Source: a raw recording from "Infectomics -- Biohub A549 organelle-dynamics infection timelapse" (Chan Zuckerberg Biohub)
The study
Live A549 human lung adenocarcinoma cells carrying fluorescent reporters are imaged in 3D over time on Mantis, a label-free and light-sheet microscope, to follow organelles with or without flavivirus. With this marker, 45 fields were exposed to dengue virus (MOI 5) and 9 were uninfected controls. Nobody chose this field for what it shows.

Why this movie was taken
It is one dengue field, from well B2. Left: fluorescence, green = SEC61B (endoplasmic reticulum), magenta = pAL40 (viral infection reporter). From general knowledge, not the record, such sensors are anchored in the ER and are built to move to the nucleus if the viral protease cuts them. Right: label-free phase, one plane. 67 frames, 30 min apart, 3 to 36 h after infection (archive times); 0.227 µm per pixel. Fluorescence is a projection that may not span the whole cell depth, at gamma 0.7 and fixed contrast; bright parts can saturate. No correction for bleaching, drift or focus. Frames 29, 40, 42 are empty (black); green is missing in 28, 30-31, 64; phase in 28, 30-31, 46, 51-53, 55, 59, 64-67.

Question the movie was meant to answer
Over this period, do the reporter's location and brightness, the ER, and cell shape and number change, and if so when and in which cells?

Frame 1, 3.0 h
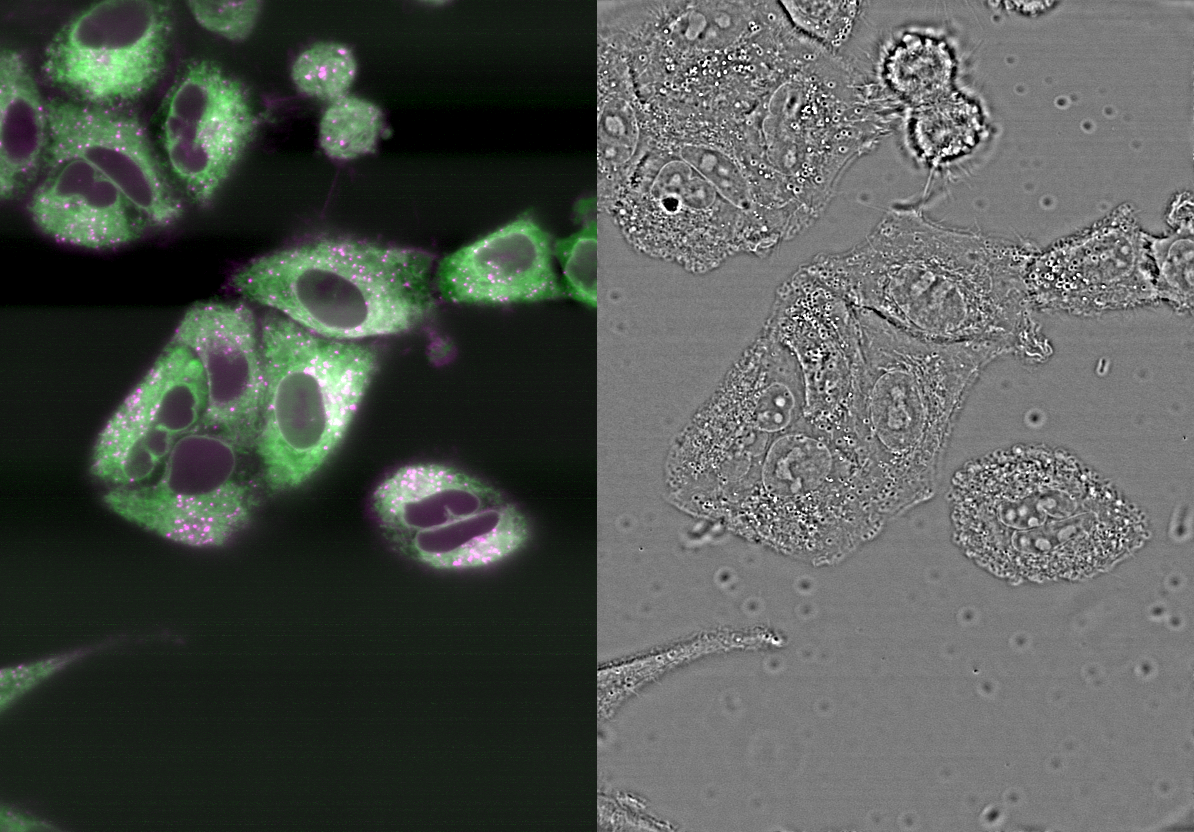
These A549 lung epithelial cells are being watched as possible hosts for dengue virus, which makes its proteins and copies its RNA on ER membranes. SEC61B, a subunit of the channel that passes new proteins into the ER, marks that membrane. The pAL40 sensor is probably tethered there too, so viral protease activity should show up as reporter leaving the cytoplasm and filling the nucleus.

At 3 h the cells look as expected before much viral protein has been made. In each, the ER forms a mesh that is dense around the nucleus, thins toward the edge and continues into the nuclear envelope as a sharp rim. The reporter overlaps this mesh and also sits in bright puncta, possibly lysosomes or aggregates. No nucleus is brighter in reporter than its own cytoplasm; the faint nuclear haze, roughly 0.4 to 0.8 of the cytoplasm, is the baseline for judging later change and may partly be out-of-focus light.

The cells already differ. Most are spread in islands with clear nucleoli, and several have paired or lobed nuclei, so odd nuclear shape alone cannot be blamed on virus. The isolated body holds two nuclei pressed together and could be one binucleate cell or two closely apposed cells. Two rounded, touching cells may be daughters of a recent division or cells losing adhesion; later frames should help decide.

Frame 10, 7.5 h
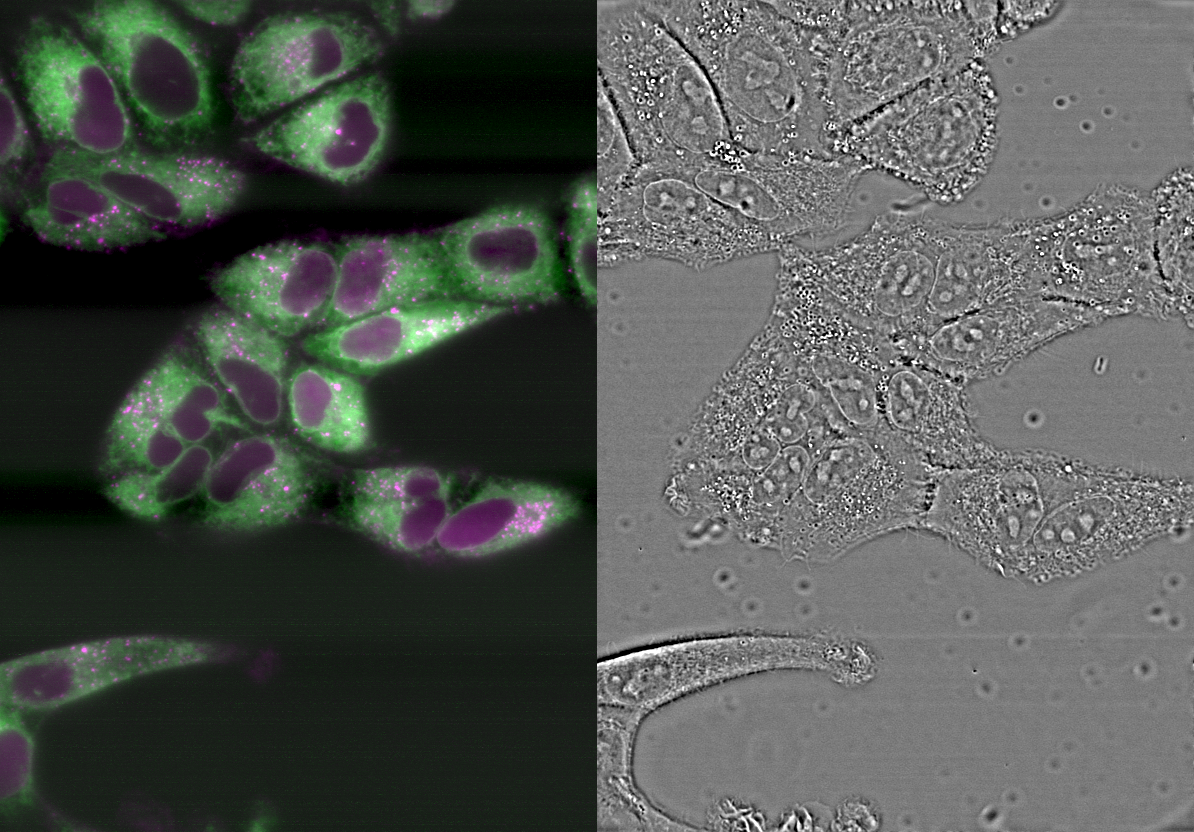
The cells are still dividing and re-spreading. The touching round pair flattened within an hour into two cells with reformed nuclei, so they were daughters, not dying cells. Three cells of the central island then divided: two were rounded or mitotic by 4 h and had paired daughters by 4.5 to 5 h; a third, mitotic at 5.5 h, had split by 6 h. During mitosis the ER was pushed aside from the chromosome region, then rebuilt a nuclear rim in each daughter. The isolated body spread, touched the island and opened an ER-poor gap between its two nuclei, so it is probably two cells.

Reporter has begun to enter the nucleus, but only in a subset of cells. The third division's daughters lead: by 7.5 h their nuclei match or slightly exceed their own cytoplasm. Mixing when the envelope opened could have contributed there, yet the signal keeps rising after the rims closed at 6.5 h. One nucleus of the formerly isolated pair, which did not divide, climbs from about half to about 0.9 of its cytoplasm while its partner changes little, so mitosis is not required. Most other nuclei hold no more reporter than at 3 h. Early viral protease activity is likely; in other cells an ER-anchored dengue sensor starts moving at about 8 h (PMC9640912). The ER shows no clear virus-like remodelling.

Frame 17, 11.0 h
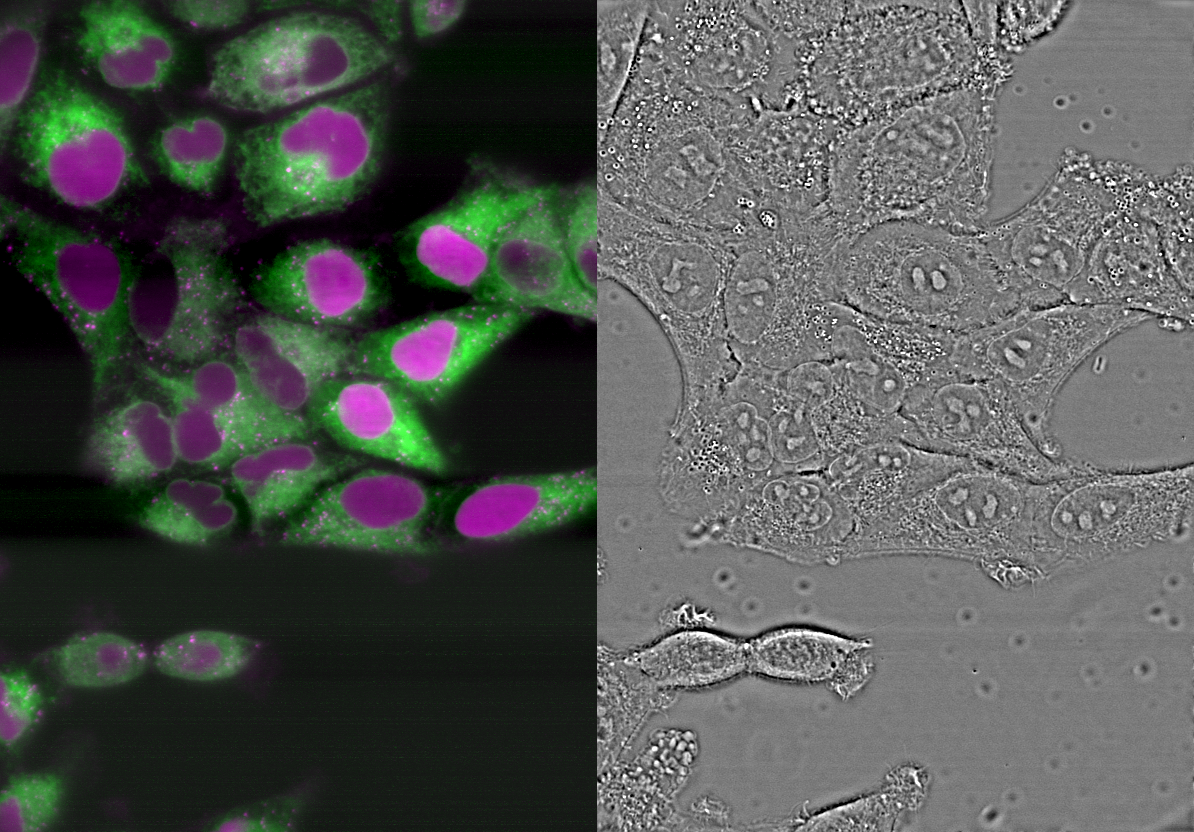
In a subset of cells the reporter is now accumulating in the nucleus, which favours cleavage by viral protease over focus or mitotic mixing. In the central island, the two sisters of the division at 5.5 to 6 h lead. Their nuclei only matched or slightly exceeded their cytoplasm at 7.5 h; they then gain reporter steadily, about doubling by 11 h to several times their own cytoplasm, while their puncta fade. This happens more than four hours after their nuclear envelopes closed. Several other cells follow, yet close neighbours stay dim and keep their puncta, so the response is cell by cell, as uneven infection would produce. Nuclei in uninfected wells stay dimmer than their cytoplasm at this time, so basal cleavage is an unlikely cause.

Infection has not visibly stopped division: three more cells divided, one by 10 h and two by 10.5 h. In the upper-island pair, reporter was not concentrated in nuclei at 10.5 h but filled both new nuclei by 11 h, as expected of a released, importable fragment. The ER looks brighter in the strongest responders, possibly because of cell thickness, but its mesh and rims remain intact.

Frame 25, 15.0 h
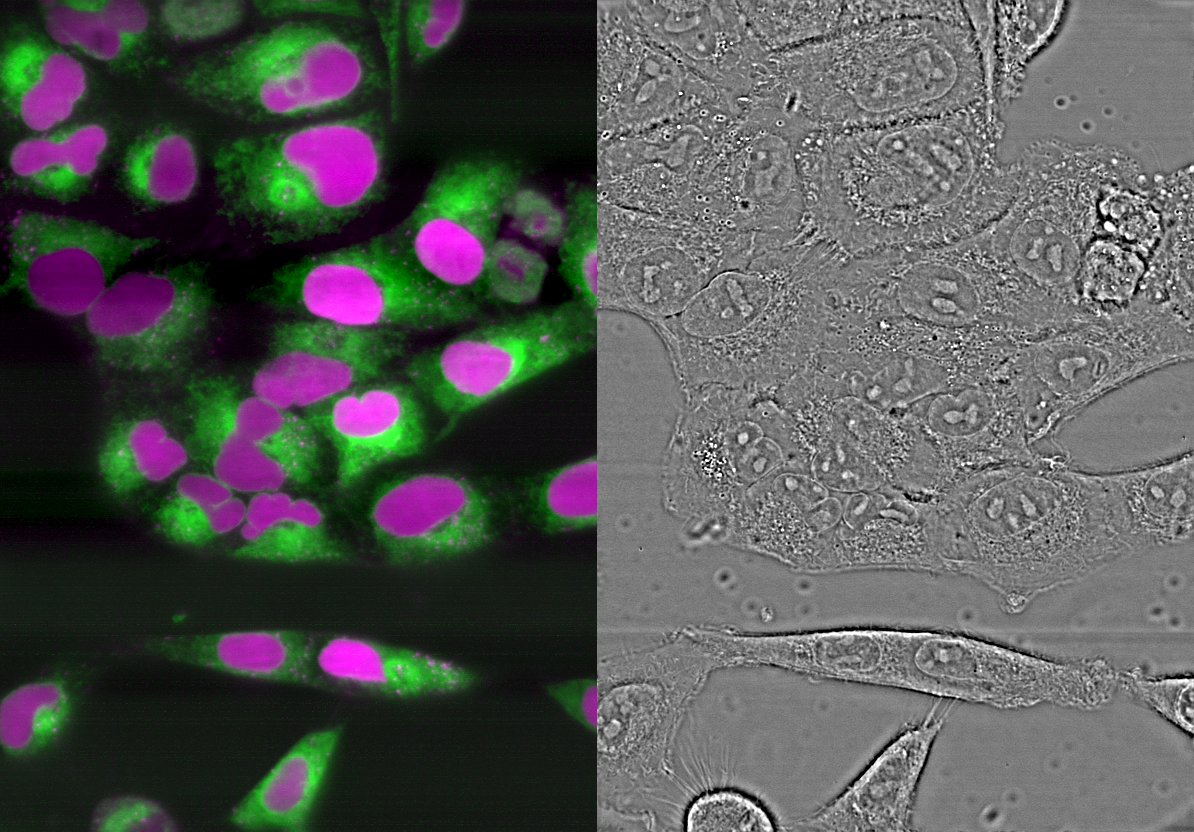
Reporter release has spread from a subset to nearly every cell. Nuclei that were dim at 11 h, including the lobed cells of the central island and the large cell at the top, fill steadily over the four hours as many cytoplasmic puncta fade. The earlier split between responders and dim neighbours therefore now looks mostly like a difference in timing. At MOI 5 nearly all cells could be infected, with viral protease accumulating at different rates. Slow basal cleavage does not explain it, because at 15 h nuclei in uninfected wells still hold only about 0.6 to 0.7 of the reporter level of their cytoplasm, against about five times the cytoplasm here.

ER now gathers into dense patches beside many nuclei, some in nuclear notches. The central strong responder goes from an oval to a notched nucleus in the last half hour. Perinuclear replication membranes could contribute, but ordinary ER crowding could too.

Strong signal still does not block division. An upper-left responder rounds at 12.5 h, and both daughters have filled nuclei by 13 h. A right-hand cell, its nucleus filling by 13.5 h, rounds and loses that nuclear pool into the cytoplasm by 14.5 h, as expected when the envelope opens, then becomes two small cells by 15 h.

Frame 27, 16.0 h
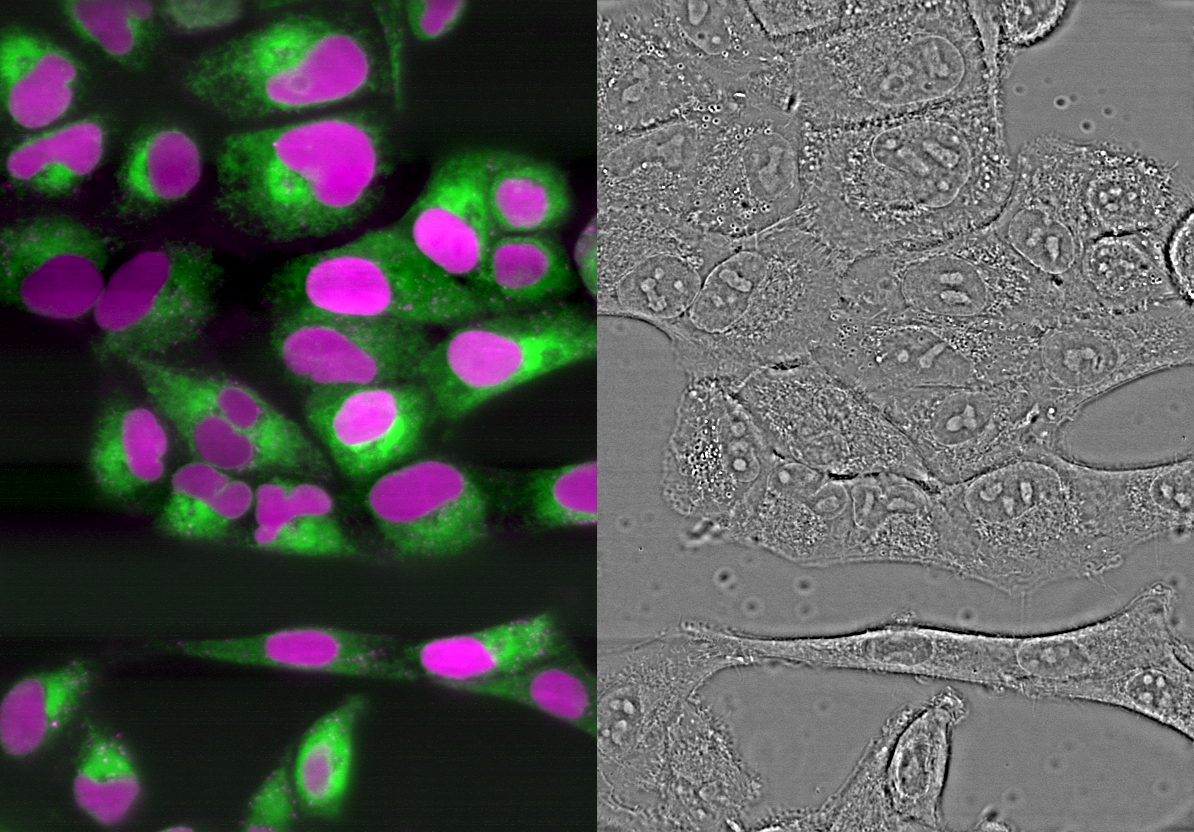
Released reporter is being re-imported after division. The two right-hand daughters, with diffuse reporter and dim nuclei at 15 h, have concentrated it in their nuclei by 15.5 h and flatten with clear nucleoli by 16 h. So quick a return suggests that reporter cleaved before mitosis is being re-imported, with little new cleavage needed. A rounded cell near the lower island likewise spreads and fills its nucleus, though its division was not seen. A cell at the right edge has rounded and lost its nuclear pool, probably entering mitosis.

The central strong responder's nucleus is oval again by 15.5 h while dense ER still hugs one side, so the notch I highlighted was transient and is weak evidence for viral remodelling.

A lobed-nucleus neighbour now elongates; its nuclear reporter dims and its nucleoli leave the phase plane, yet ER rims still surround both lobes. It may be lifting or preparing to divide. Elsewhere, the nuclear signal is largely steady.

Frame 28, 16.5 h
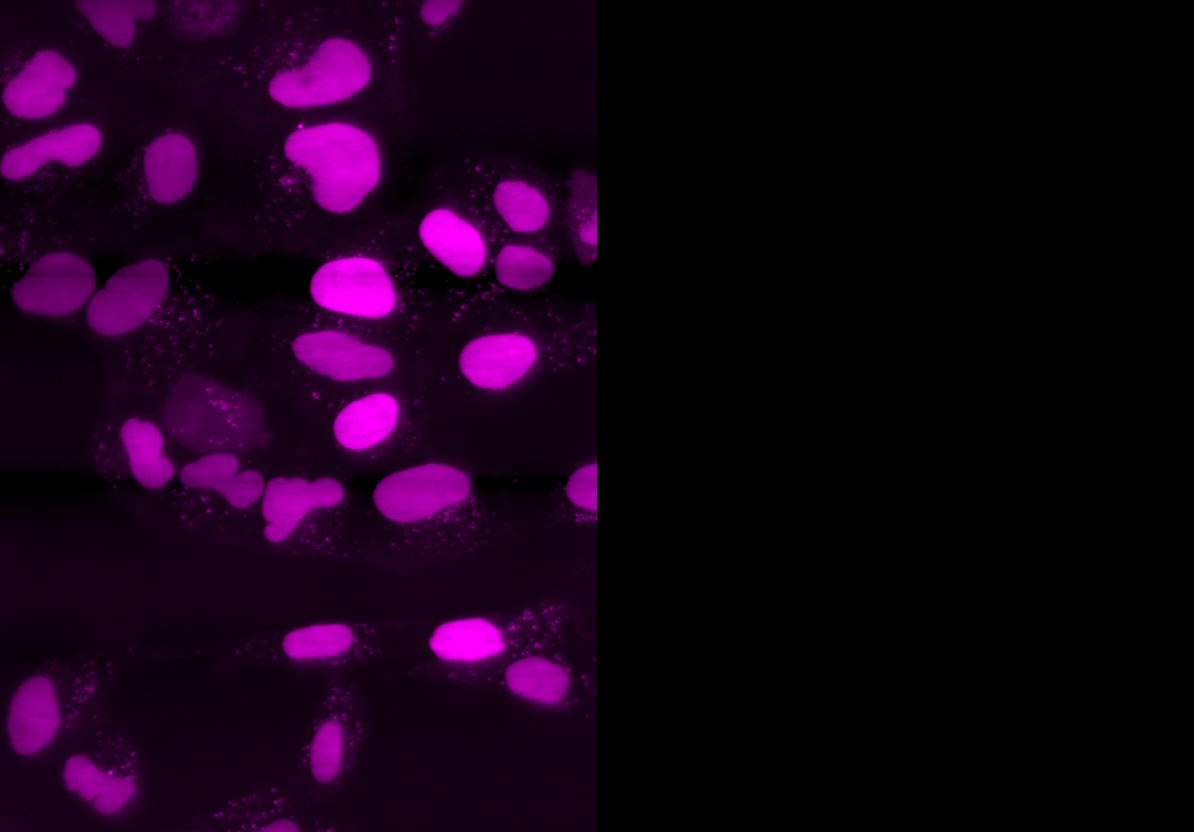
The lobed-nucleus cell of the central island has probably entered mitosis, which favours preparing to divide over lifting. At 16 h reporter still filled two distinct nuclear lobes; now both outlines are gone and a faint, even haze spans a more compact cell, with puncta clustered inside it. Both lobes emptied within the same half hour, as expected if one cell-cycle signal dissolved their envelopes together. The released fragment would then dilute into the whole cell volume, so the dimming need not mean reporter loss. Envelope rupture in a dying cell remains possible, but the haze stays within the cell. Re-formed daughter nuclei would settle it.

Its neighbours keep sharply filled nuclei, so this is one cell's event. Many still hold cytoplasmic puncta, so some reporter remains outside nuclei, perhaps uncleaved or in lysosomes. With only the reporter recorded here, ER remodelling cannot be judged.

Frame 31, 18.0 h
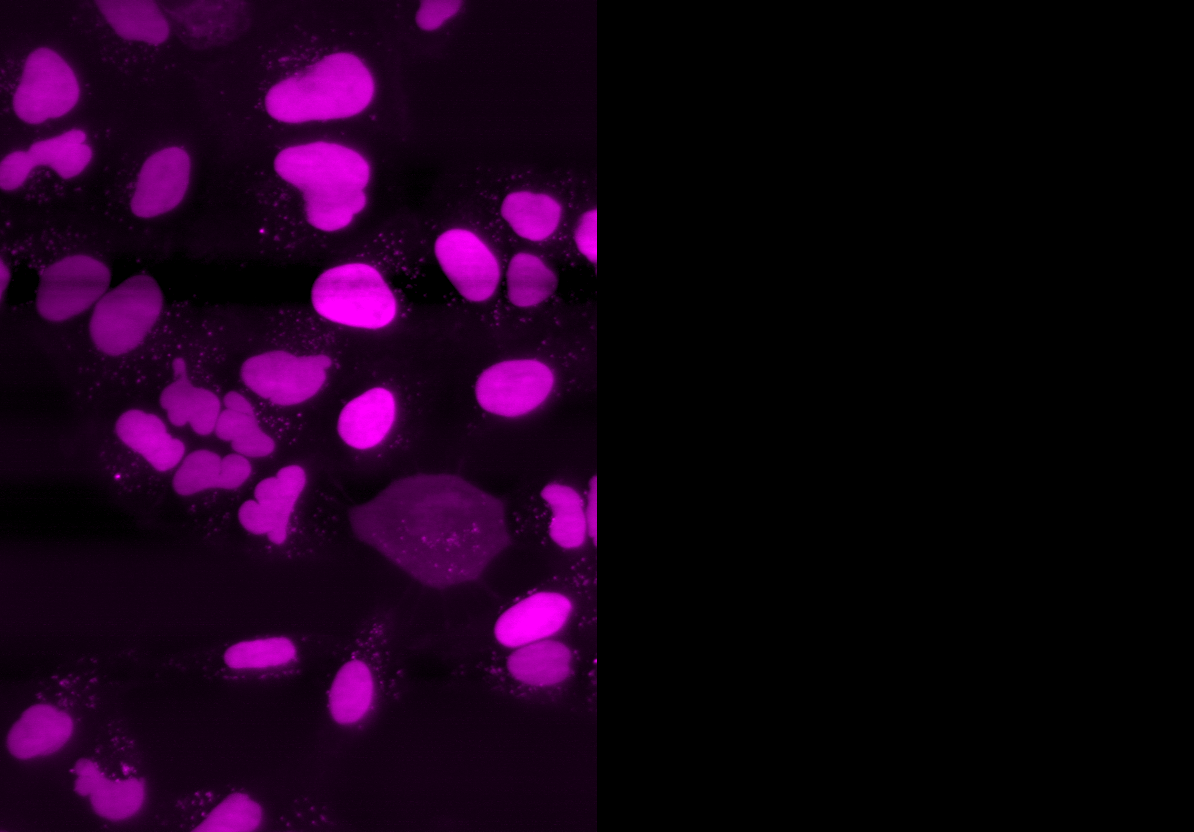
The central-island cell that lost its nuclear outlines at 16.5 h did divide: by 17.5 h two reporter-filled nuclei lie in its place, ruling out envelope rupture in a dying cell. Both daughters have lobed nuclei like their parent's, perhaps because their envelopes closed around unevenly gathered chromosomes.

A cell at the right edge goes through the same cycle. Its filled nucleus gives way to diffuse reporter in a blebbing body by 17.5 h, yet a lobed, filled nucleus is there at 18 h beside a probable sister. Blebbing alone could suggest apoptosis, but this recovery fits late division, when cortical tension often produces blebs.

The large neighbour below the island keeps a filled nucleus until 17.5 h, then by 18 h spreads reporter through a polygonal body held by thin retraction fibres, probably entering mitosis. Reporter release still has not stopped cell cycling. Most other nuclei stay filled, and with the ER signal absent, its remodelling remains unknown.

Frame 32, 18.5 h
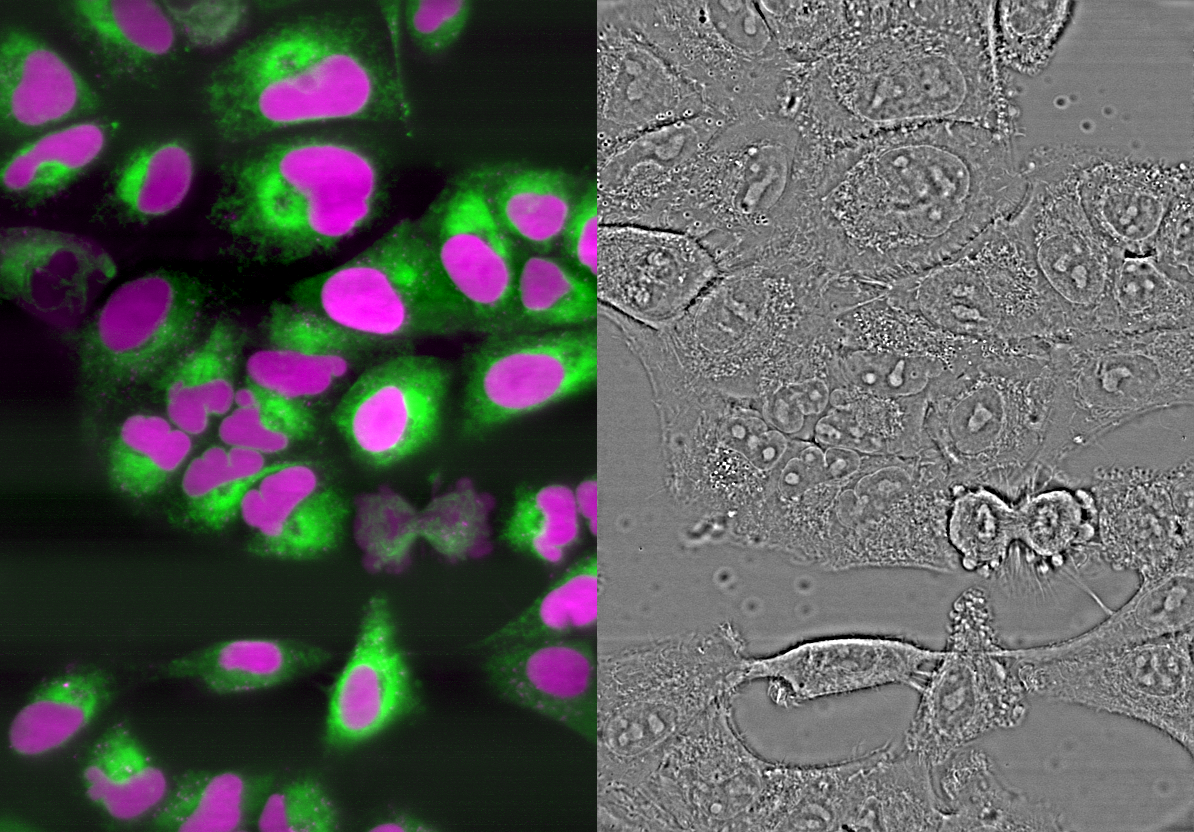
The large cell below the central island, which I thought was entering mitosis at 18 h, is now in cytokinesis. Its body is pinched into two lobes joined by a narrow bridge, with an elongated, probably chromosomal mass in each. Cleavage is the fast step, falling within one half-hour interval. Reporter is still diffuse, so import into daughter nuclei has not visibly begun. The reporter also fills polar blebs that hold little SEC61B, as expected of soluble fragment rather than ER-anchored sensor.

At the left edge, one of two paired cells has lost its filled nucleus. Its reporter is diffuse around an ER-poor centre and its body is contracted, so it has probably entered mitosis, while its neighbour stays in interphase.

With ER visible again, the island daughters have rims around their lobes, so their envelopes have largely re-formed. Dense ER still sits beside many nuclei, some with hollow centres. These could be Golgi or centrosome regions excluding ER, so they are not clear evidence of viral remodelling.

